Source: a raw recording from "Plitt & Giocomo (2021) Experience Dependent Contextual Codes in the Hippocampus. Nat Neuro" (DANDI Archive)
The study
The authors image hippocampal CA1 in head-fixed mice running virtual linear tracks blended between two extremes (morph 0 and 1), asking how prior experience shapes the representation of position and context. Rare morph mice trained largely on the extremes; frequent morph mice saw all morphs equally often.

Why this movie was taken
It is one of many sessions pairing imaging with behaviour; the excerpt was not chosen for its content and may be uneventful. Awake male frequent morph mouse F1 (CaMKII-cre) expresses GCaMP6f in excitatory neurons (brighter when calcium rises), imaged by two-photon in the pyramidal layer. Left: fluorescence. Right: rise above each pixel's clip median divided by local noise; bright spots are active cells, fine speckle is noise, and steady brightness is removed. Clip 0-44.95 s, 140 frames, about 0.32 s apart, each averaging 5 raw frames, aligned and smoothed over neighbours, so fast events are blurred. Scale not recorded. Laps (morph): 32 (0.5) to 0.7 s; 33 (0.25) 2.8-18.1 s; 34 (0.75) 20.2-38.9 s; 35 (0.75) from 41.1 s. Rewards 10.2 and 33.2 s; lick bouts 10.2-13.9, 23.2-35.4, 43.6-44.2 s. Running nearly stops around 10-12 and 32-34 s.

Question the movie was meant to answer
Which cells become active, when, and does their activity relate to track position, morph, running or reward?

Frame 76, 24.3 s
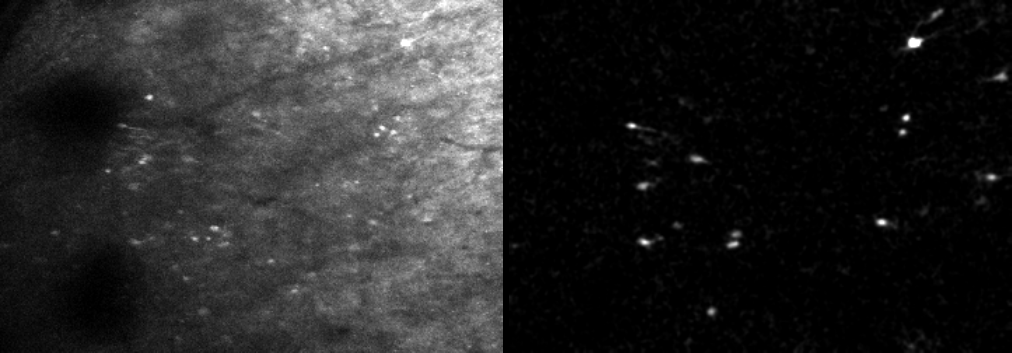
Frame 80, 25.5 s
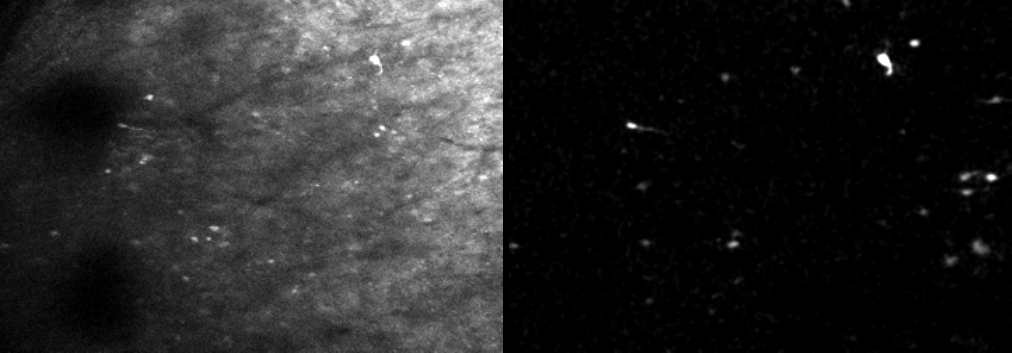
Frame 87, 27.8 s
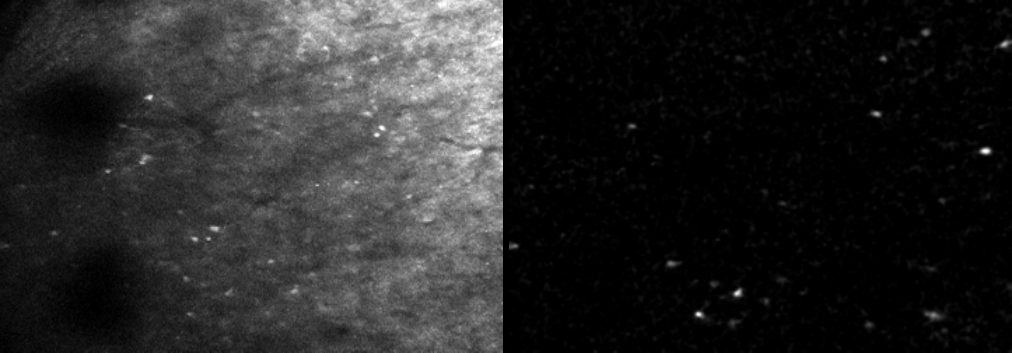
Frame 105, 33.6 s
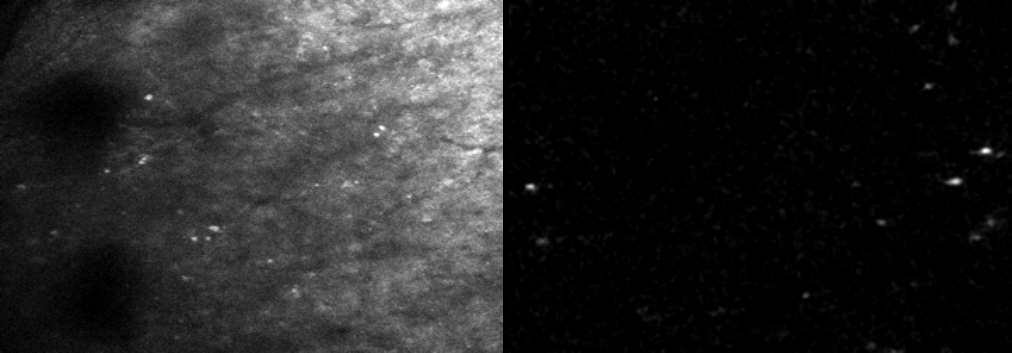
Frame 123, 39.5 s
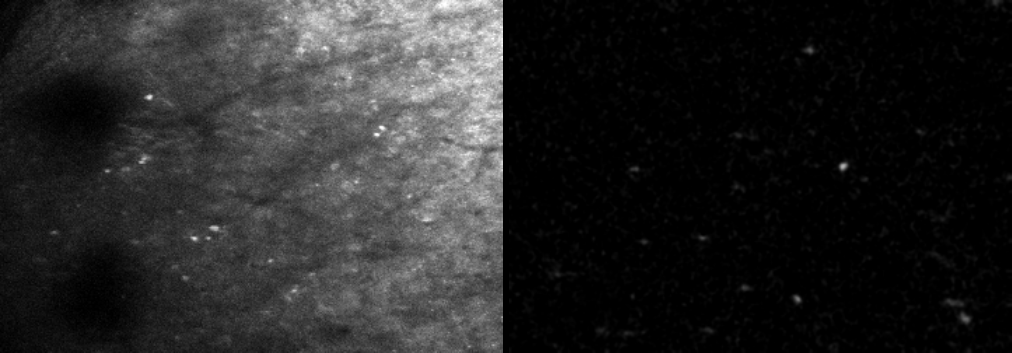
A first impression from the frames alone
A cell silent on lap 33 fires an exceptionally strong burst on lap 34, then fires earlier on the track on lap 35: possible place-field birth by a plateau event. Seen: this cell is silent on this stretch of lap 33. On lap 34 it rises from faint to intense within about a frame near 25.2 s, saturates the map, shows in raw fluorescence with its process lit, and lasts about 2 s. On lap 35 it is intense again by 44.6 s, starting near 120 cm instead of 150 cm (position from the notes). Known: in CA1, a dendritic plateau can create a place field in one lap (behavioural timescale plasticity), and the new field usually lies before the plateau position. Inference: an abrupt, very large first event, dendritic involvement and a backward shift on the next lap all match that pattern. A field tied to morph 0.75 that existed earlier in the session fits equally well.

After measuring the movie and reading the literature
Silent-then-loud hippocampal cell probably has an established field
One mouse hippocampal cell was silent on one lap's early stretch, burst strongly on the next and started about 38 cm earlier on the lap after that, but what looks like the same cell also fires there in another session, so this is more likely an on-and-off place cell than the birth of one.

What cannot be tested comes first. Whether lap 34 gave this cell its field needs earlier and later laps and the session dates; the clip has three laps and no dates. A plateau cannot be seen at 0.32 s per frame. What follows concerns 1 cell.

Seen: the cell is at baseline up to 303 cm of lap 33 (it rises weakly, z 4, at 429-440 cm). On lap 34 it reaches z 20 within two frames, half-rising at 156 cm, 1.9 s wide. On lap 35 it half-rises at 118 cm. Its process is 3.7 times, and unclipped soma pixels 2.4 times, brighter on lap 34. It is not singular: 12 of 123 spots, itself included, are silent on lap 33 and reach dF/F 0.5 on lap 34, and 29 of 123 have larger displayed peaks, though clipping blunts the ranking.

Excerpting matters. The clip stops at about 140 cm of lap 35, so only a backward shift could be seen; 4 of 4 mid-track spots active on both laps peak earlier on lap 35. Frame averaging and smoothing blur the rise, and clipping hides peak size, but neither produces the event. Overlapping cells in this plane were not separated by any sorting.

A large event, then a smaller and earlier one, is what PMC12483510 calls BTSP-like. It required 17 silent laps; here there is one, in another morph.

The best evidence is 1 other session of the same mouse, rec_15970234. The patch match is unique (0.84 against 0.45), and an active soma with the same hook lies within 1.4 px; chance of any spot within 1.5 px is 0.5%. It fires there on 1 of 2 laps, lap 22, from 106 cm, peaking near 150 cm. Only 2 of 104 spots peak in that stretch on lap 22, 7 of 104 on either lap. Onset there is nearer lap 35 than lap 34, so lap 34 may have been a late, strong pass through an existing field (inference). Morphs disagree with a fixed 0.75 preference: 0.25 active and 1.0 silent there; the reverse tendency here.

Against this reading: one lap; a second event near 327 cm; no significant cross-session agreement over 29 matched spots (p = 0.08); unknown session order; and the strong process signal on lap 34, which suits a plateau-like event.

I put an established, unreliable field at about 60% and birth at about 15%. Neither mechanism was tested. The source paper could not be opened. Field birth, backward shift and instability are all in print, so nothing new is left beyond one more incomplete example.

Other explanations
1. Place-field birth by a plateau event on lap 34, about 15%. For: quiet stretch on the lap before, abrupt long event, process and soma brighter than on the next lap, earlier onset next lap. Against: one preceding lap (other morph), one cut-off following lap, direction of shift partly forced by the cut-off, activity on the same stretch in another session. Cause untested.
2. A strong or plateau-like event in a cell that already had a field, with or without reshaping it, about 12%. For: lap 34 is much the brightest event, and the cell is active there in the other session. Against: no earlier lap of the same context to compare.
3. A strict morph 0.75 (high-morph) field, about 8%. For: quiet at 0.25, active on both 0.75 laps. Against: in the other session it fires at 0.25 and not at 1.0.
4. Artefact, under 2%. Against: soma and process visible in raw fluorescence, and the same shape on three laps over two sessions. A bright neighbour at (43,405) is lit from frame 76, before and apart from this cell.
Remaining few per cent: chance or misidentified match between sessions.
A shift shared by the network between laps 34 and 35 may explain part of the 38 cm: 4 of 4 mid-track spots peak earlier. But of nine other spots with onsets on both laps, eight shift by 8 cm or less and one by 99 cm forward; all nine start within 35 cm on lap 34, so they say little about mid-track.

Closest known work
Nearest: PMC12483510 (passages opened). CA1 two-photon imaging in familiar virtual corridors; new fields are BTSP-like when formation-lap gain is positive and the field shifts backward (n = 311; 58 non-BTSP-like). Same: a large event, a smaller one next lap, earlier in space. Differs: they required at least 17 silent laps; here one lap of another morph. They also show that larger solitary transients often form no field. Nothing is left as new beyond one further, incomplete example.
PMC8137926 (passages opened): CA1 fields in new environments shift backward and forward lap to lap and many are unstable between days.
PMC8776257 (passages opened): induced and spontaneous plateaus move existing fields towards the plateau position, by intracellular recording. Here the next onset lies before the lap 34 onset.
PMC9065029, PMC10706252 (openings of abstracts only; not opened): drift and the fate of fields.

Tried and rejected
- Population check of fields across sessions: 29 matched of 101 testable spots, median closest distance 45 cm against 68 cm shuffled, p = 0.08; share within 30 cm 31% against 23%, p = 0.16. Against my reading as a general rule.
- Onset shifts in all six movies: excluding the target, 11 of 31 listed pairs differ by 37 cm or more, 7 backward and 4 forward. Spots are unsorted, morphs often differ and positions are interpolated; used only to show that such differences are common by this measure.
- A soma-rim region to avoid clipping was too weak; never-clipped soma pixels and the process were used instead.
- Process-to-soma ratio is higher on lap 34 (0.84 at frame 80) than lap 35 (0.38) or the other session (0.43), but soma clipping inflates the first. With never-clipped pixels it is 1.08 against 0.70. This leans towards strong process involvement, so it counts for rivals 1 and 2, but does not show a plateau.

